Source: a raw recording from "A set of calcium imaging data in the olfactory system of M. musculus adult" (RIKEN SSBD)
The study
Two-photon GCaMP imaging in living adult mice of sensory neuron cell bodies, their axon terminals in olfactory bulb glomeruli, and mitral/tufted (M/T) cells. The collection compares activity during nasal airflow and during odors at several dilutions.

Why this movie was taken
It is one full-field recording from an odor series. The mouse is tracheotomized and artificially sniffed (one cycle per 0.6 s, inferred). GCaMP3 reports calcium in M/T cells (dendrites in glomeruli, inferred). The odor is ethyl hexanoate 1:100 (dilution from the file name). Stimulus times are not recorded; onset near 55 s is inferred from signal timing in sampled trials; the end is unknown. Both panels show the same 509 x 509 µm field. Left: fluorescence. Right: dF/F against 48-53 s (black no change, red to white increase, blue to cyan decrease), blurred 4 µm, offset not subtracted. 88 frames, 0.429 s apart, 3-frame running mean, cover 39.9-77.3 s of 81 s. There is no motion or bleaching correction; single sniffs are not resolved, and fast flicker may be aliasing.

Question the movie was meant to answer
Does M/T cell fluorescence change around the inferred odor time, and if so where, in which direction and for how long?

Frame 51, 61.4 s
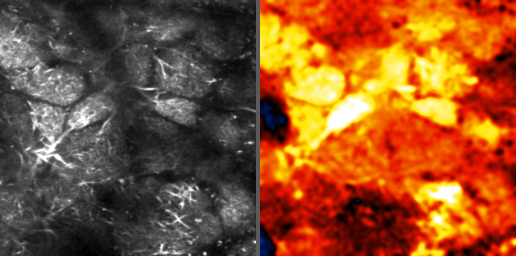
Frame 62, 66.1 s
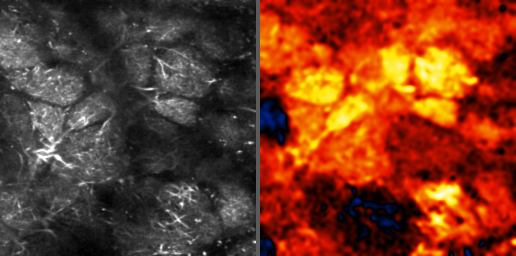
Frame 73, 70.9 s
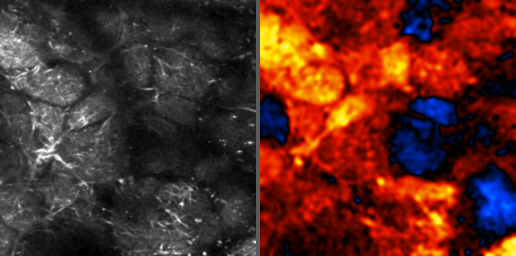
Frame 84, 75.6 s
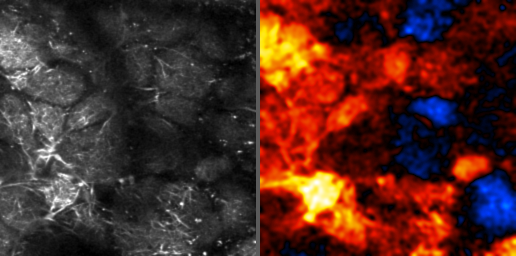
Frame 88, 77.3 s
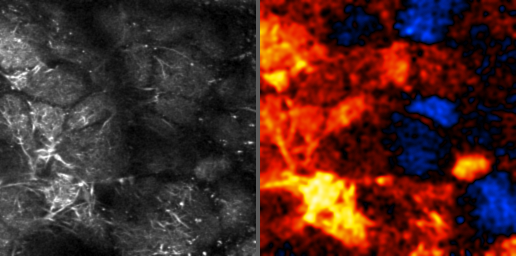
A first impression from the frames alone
Late-excited outputs flip to long suppression and lose their sniff-linked ripple. The frames show these units raised until about 67-68 s, then falling as sharply bounded units to roughly 20-30% below reference and staying low to the end. Earlier measurements in the notes found their 1.5 s ripple gone after about 70 s while the oval and top-left glomeruli kept it. Inference: airflow still reaches the nose but these outputs have lost their sniff-driven baseline. Masking or hyperpolarization of their mechanosensitive sensory neurons, or lasting inhibition, could explain it.

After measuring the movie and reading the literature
After an odor, some glomeruli stop following sniffs
In three repeats of one odor trial in one field, the same four units of the mouse olfactory bulb were excited by the odor, then fell about 10-30% below their resting brightness with a weaker or absent sniff-linked pulse, while two other regions kept pulsing.

No blank-valve trial, sensory-terminal recording or sniff-resolved scan exists here, so the cause cannot be tested. What follows is three trials of one field in one animal.

At rest, some mitral/tufted dendrites pulse with air moving through the nose. Three named units, and a fourth not listed by the first reader, are strongly excited by the odor, fall together at 68.3-69.1 s and stay below rest to the end of the clip. This happens in 12 of 12 unit-trials. The depth is 21-29% in two named units and 9-15% in the third and fourth. The fall respects glomerular borders and neighbours rise meanwhile. Drift and bleaching do not fit.

A 0.6 s sniff sampled every 0.43 s should appear as a 1.5 s ripple, which is where the baseline peak lies. Its phase along the scan mostly has the sign expected of aliasing, with scatter. Ripple falls below every similar pre-odor window in 12 of 12 unit-trials: to near noise in the three named units, only partly in the large one. A corner region keeps amplitude and phase, so airflow very probably continues (inference). Whole-field motion at that frequency is at most 0.017 px. The three-frame average shrinks the ripple equally before and after and cannot create the loss.

Several measurements limit the claim. The oval and top-left glomeruli, offered as units that kept the ripple, gained it. One region at the top lost its ripple in 3 of 3 trials while staying 14-17% above rest. The bottom-centre unit kept its amplitude but shifted phase by about half a cycle. In blind blocks, ripple more than halved in 16 of 23 suppressed, 4 of 15 near-rest and 7 of 71 raised sniff-coupled blocks. Suppression and sniff loss therefore go together strongly but are separable. 'Late-excited' does not define the group.

Sensory neurons left hyperpolarized or silent, inhibition within the bulb, and altered local airflow all remain possible. M/T suppression usually mirrors lower glutamate input in published work (PMC8059884), while the lower-right unit dips 10-14% before its own excitation, as early inhibition would produce. Lingering odor masking fits poorly with a drop below rest (inference). GCaMP3 sees low calcium badly, so silence is not shown.

The nearest paper opened, PMC13066794, already reports lasting inverted after-states in mouse glomeruli. What remains is the accompanying sniff uncoupling. The likely source, Iwata et al. 2017, could not be read and may plot these trials. This is a repeatable case of a known kind.

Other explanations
1. Drift, focus or motion: unlikely (about 0.02). Drift is at most about 0.5 px. Whole-field shift at the ripple frequency is at most 0.01 px before odor and 0.017 px after. Local or axial motion was not tested.

2. Bleaching, saturation or a display floor: unlikely (about 0.03). At most 0.02% of pixels in the lower-right, top and large units are at zero after the odor (compact not tested); other units rise.

3. Ripple hidden by lower brightness: unlikely (about 0.05). Brightness falls 10-30%, ripple by 80-95% in the named units.

4. Projection, averaging or excerpting: the 3-frame mean keeps only about 19% of a 0.66 Hz signal and would do so before and after alike, so it cannot create the loss, but absolute sniff amplitude is unknown. Aliasing means a sniff-rate change after odor could move the ripple frequency; corner and bottom-centre still peak near 0.66 Hz in most movies, against that. The clip ends at 77.3 s, so duration is only 'at least 8 s'.

5. A change in sniff timing or response phase within a unit: partly open (about 0.15). Bottom-centre shows that phase can move; cancelling phases among cells in a unit could shrink the ripple without silence.

6. GCaMP3 is insensitive near resting calcium, which could flatten a remaining ripple (about 0.3 that it contributes).

7. Valve or nasal flow change lowering mechanical drive in part of the epithelium: not excluded without a blank (about 0.15). The region that lost ripple without suppression makes this somewhat more credible.

8. Blood-volume absorption: unlikely (about 0.03), given sharp unit borders and opposite signs next door.

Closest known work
Nearest: PMC13066794 (opened). Mouse M/T glomerular dendrites with GCaMP6f: ON and OFF patterns are anticorrelated (median 123.8 deg), and odor remains decodable through the 50 s interval. Same: excited units go into an inverted lasting after-state. Left as new: the suppressed units also lose sniff-linked modulation; I did not find that in the passages read.

PMC8059884 (opened): M/T suppression nearly always accompanies suppressed glutamate input; biphasic glutamate responses in 3.5% of pairs. Differs: scored only to 0.5 s after odor.

PMC13116878 (opened): glomerular baseline depends partly on airflow. Differs: no post-odor loss in the passages read.

PMC6597857 (opened): artificial inhalation, M/T imaging; clean-air responses in 9.5% of superficial tufted cells, 0 of 89 mitral cells. Differs: 0.25 Hz, no post-odor loss in the passages read.

PMC4585128 (opened): a 30 s odor reduces later odor responses for minutes, attributed in its title to reduced peripheral input. Differs: tests odor pulses, not resting drive.

PMC7198493 (opened): OMP-knockout sensory neurons are silenced by repeated odor or mechanical stimuli. Differs: heterozygous cells resist.

PMC7335155 (opened): odor antagonism in sensory neurons; mixtures.

PMC3610170 (opened): off responses from sniff bursts in awake mice.

PMC11908152 (opened): no matching passage. Inagaki et al. 2020: reference list only.

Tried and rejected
A whole-field frequency pick chose 0.50 Hz (the search edge) in movies 8 and 9; those maps were discarded and 0.663 Hz was used. The a check correlations of ripple amplitude with post-odor level (-0.29, -0.19, -0.05) were weak. A bottom-edge control was too dark and noisy. Ripple phase slope along the scan is negative in most regions, as aliasing of a 1.67 Hz sniff predicts (-1.0 deg/row), but ranges from -0.3 to -3.3, and compact gave +0.10 in movie 9. Lower-right's and compact's best post-odor frequencies are not meaningful at noise level. Post-odor frequency in the corner varied (0.685, 0.640, 0.565). Claims dropped: 'late-excited' units as the defining class; oval and top-left keeping the ripple; ripple loss confined to suppressed units; complete ripple loss in the large unit.

